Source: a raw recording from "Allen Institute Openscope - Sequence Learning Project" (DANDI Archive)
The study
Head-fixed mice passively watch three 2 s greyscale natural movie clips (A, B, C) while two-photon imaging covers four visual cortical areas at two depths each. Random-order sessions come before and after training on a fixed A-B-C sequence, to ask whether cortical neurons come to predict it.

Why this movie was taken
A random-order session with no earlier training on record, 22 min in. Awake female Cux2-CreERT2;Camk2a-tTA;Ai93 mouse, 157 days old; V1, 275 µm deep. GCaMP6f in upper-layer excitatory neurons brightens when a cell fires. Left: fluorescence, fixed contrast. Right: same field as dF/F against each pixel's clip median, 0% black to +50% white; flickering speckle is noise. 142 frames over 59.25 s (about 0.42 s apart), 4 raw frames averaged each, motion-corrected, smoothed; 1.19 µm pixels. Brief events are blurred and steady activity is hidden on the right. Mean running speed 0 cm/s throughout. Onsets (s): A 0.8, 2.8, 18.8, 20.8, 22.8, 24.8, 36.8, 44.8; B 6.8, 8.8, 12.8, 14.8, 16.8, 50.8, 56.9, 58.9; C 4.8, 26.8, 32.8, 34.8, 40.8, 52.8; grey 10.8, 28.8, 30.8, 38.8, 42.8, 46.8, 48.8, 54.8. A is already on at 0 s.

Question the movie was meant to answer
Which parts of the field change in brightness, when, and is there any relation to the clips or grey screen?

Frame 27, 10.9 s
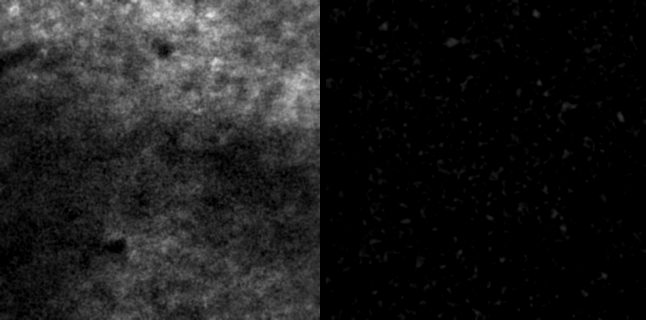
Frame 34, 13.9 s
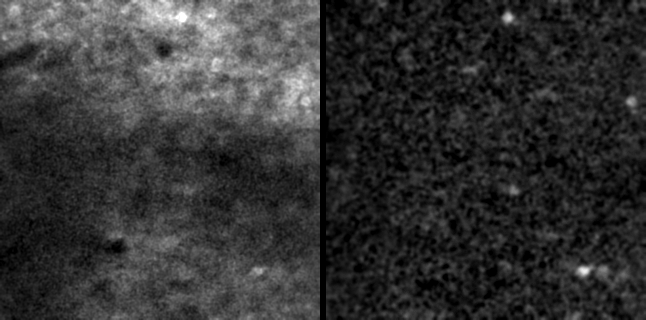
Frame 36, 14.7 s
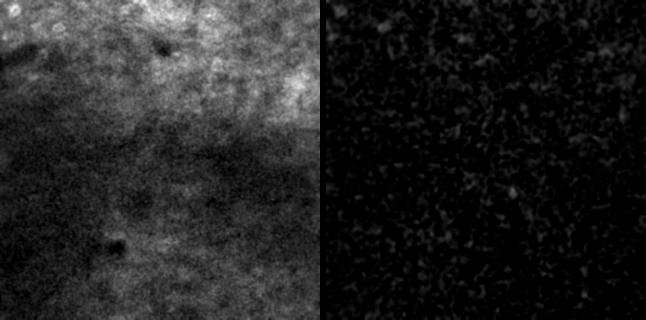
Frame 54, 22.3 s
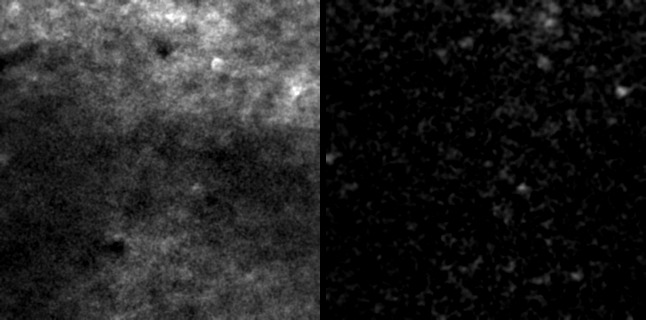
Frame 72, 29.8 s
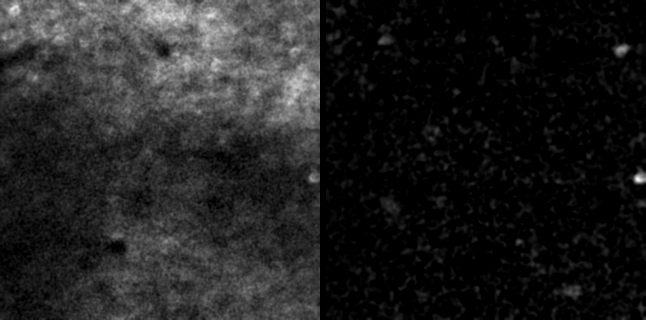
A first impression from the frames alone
Mid-B population rise looks larger when B follows grey than when it follows a movie. Notes give field-wide peaks of about 3% for the B showings at 6.8 s (after C) and 8.8 s (after B). They give about 6, 7.5 and 6% for those at 12.8, 50.8 and 56.9 s, all after grey. The seven-showing mean of 4.0% at 1.1 s leaves the B-after-B showings at 14.8 and 16.8 s probably smaller too. Established: visual cortex adapts to recent contrast and to repeated stimuli. Inference: recent movie input may depress the shared response to B, and grey may let it recover. Alternative: all three grey periods before B contained somatic bursts late in grey (12.6, 50.4, 56.7 s), so carried-over network excitability or arousal could raise the response.

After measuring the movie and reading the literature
Grey screen may slightly lift the next response
In one minute of recording, the 3 showings of movie clip B that followed a grey screen gave higher field-wide brightness peaks than the 4 that followed a movie, but five other recordings show at most a much smaller difference, so the size seen here probably owes much to chance or brain state on a few trials.

What could not be tested comes first: pupil size and the full session were unavailable, so cause is open.

Clip B drives this V1 field as a whole. About 1.1 s into a showing the diffuse fluorescence between cell bodies rises everywhere, in near proportion to brightness, without image shift. Clip-specific responses are detectable in all six movies.

The reader's ranking is right. All three B showings after grey (6.0, 7.5, 6.3%) exceed all four after a movie (2.9, 2.6, 3.7, 1.6%). With seven trials p cannot fall below 0.029. Clips A and C lean the same way here (3 v 11 showings, p = 0.024).

Part of the gap is starting level. After a movie, B begins from an undershoot of 2-3%; two of three after-grey showings begin near zero. From trough to peak, 12.8 s (6.3%) barely exceeds the best after-movie showing (6.1%). The other two after-grey showings fall in the last 10 s, when the signal fluctuates most. More somata were active just before all three, but 16.8 s also had a busy start and the smallest peak.

The effect does not repeat at this size. In five other movies B after grey (12) and after movie (39) differ by 0.33 SD (CI -0.08 to 0.72), not 1.46, and by -0.15 SD trough to peak; a 0.75 SD effect added to the data is found easily. None of the five is significant for B alone. Same-mouse V1 eleven days later gives equal peaks, on two after-grey trials.

Some measurements go against dismissing it. Pooling all clips in the other movies gives +0.29 SD after grey (30 v 77 showings, p = 0.032, uncorrected), and in 6 of 7 cases a grey-led B exceeded the B straight after it, 5 of 6 outside this movie. Somata show no such effect there (-0.45, p = 0.90), although they do in this movie (p = 0.022).

I therefore infer a small history effect is possible, and that its size here was inflated by variable gain or state and by a short excerpt. Averaging or display cannot sort trials by history; a 59 s sample can. Mouse V1 adaptation is known: awake pyramidal cells depress and sensitize in balance (PMC8873261); variable movie gain (PMC8397750), arousal cycles (PMC12021030) and coherent neuropil (PMC5519560) are also published. No project paper was found, and the record reports no such analysis. Full-session regression on preceding stimulus, pre-onset activity and pupil would decide.

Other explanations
1. Movie input depresses the next response and grey lets it recover. A small effect (up to about 0.7 SD) about 35%; one as large as seen here, in general, about 5%. For: items e, f and g; LM 5.7% (1 trial) v 2.5%; in the other V1 mouse both grey-led runs start highest (6.0 then 3.7, 4.6, 2.3; and 6.0 then 3.0, 5.6). Against: B alone not significant in 0 of 5; trough-to-peak B -0.15 SD; no somatic counterpart in other movies; second run is not a steady decline; PM run rises (0.7 then 2.2, 2.7, 1.9). Order B-after-B v B-after-A/C in other movies: -0.18 (SE 0.13, n = 19) v +0.03 (SE 0.17, n = 20) SD, not distinguishable.
2. Carry-over of late-grey bursts or arousal: plausible contributor. For: item d. Against as sole cause: 16.8 s had 7.0 active somata before onset and the smallest peak; r in the other movies is 0.30, -0.15, -0.78, 0.24, 0.48; pre-onset neuropil r = -0.19 here. Pupil test cannot be run.
3. Undershoot after the preceding movie lowers the start of B: partial contributor. For: gap shrinks from 3.9 to 2.8 points when the trough is subtracted. Against: 56.9 s began at -4.5% yet reached 6.3%; item f holds after trough subtraction.
4. Motion, focus or screen light: about 3%. Slow movement in depth is not fully excluded.

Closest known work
Nearest for the effect: PMC8873261 (opened in passages). Awake mouse V1, adaptation to contrast over seconds; depressing and sensitizing pyramidal cells balance so mean activity is about constant. Same: recent-input effects in V1 calcium signals. Differs: 10 s gratings, cells not neuropil. What would be new is a grey-v-movie history effect on the shared neuropil response to a natural clip, and that is not established here.
PMC3789212 (opened in passages): contrast adaptation in mouse V1 units; gratings only.
PMC8397750 (opened in passages): repeated natural movie in mouse V1, variable response gain; every repeat follows 5 s grey, so no history comparison.
PMC12021030 (opened in passages): arousal cycles in stationary mice change visual encoding efficiency; spikes, static images.
PMC5519560 (opened in passages): V1 layer 2/3 neuropil responds reliably and fluctuates coherently over at least 200 um; gratings.
PMC10724159 (abstract only): V1 population adaptation to stimulus probability.

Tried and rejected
- Window mean minus pre-onset mean: favours grey (B in other movies p = 0.035, C p = 0.015), but biased because a preceding movie raises the pre-onset level. Not used.
- Regression with pre-onset level: grey coefficient in % points 2.97 (SE 0.99) here; 0.98 (0.54) V1 day 168; 0.55 (1.49) PM; -0.49 (0.79) other V1; -0.12 (0.20) AM; 0.24 (0.72) LM. Mixed.
- Motion, saturation, duplicate frames, light leak, timing error: no support.
- Active-pixel fraction: contaminated by the field-wide rise; replaced by locally subtracted soma count.
- Bootstrap intervals for 3 or 4 trials are too narrow to trust; permutation used. Injection into the main movie is uninformative (already at its p floor).
- Averaging and excerpting: 4-frame averaging blurs peaks but window means agree; dF/F median is shared by all trials and cannot sort them by history. The 59 s excerpt leaves 7 B trials, so chance sampling could produce the size.
- Dropped from my first draft: the claim that repeated Bs in the other V1 mouse speak against decline; a check shows they lean towards it.

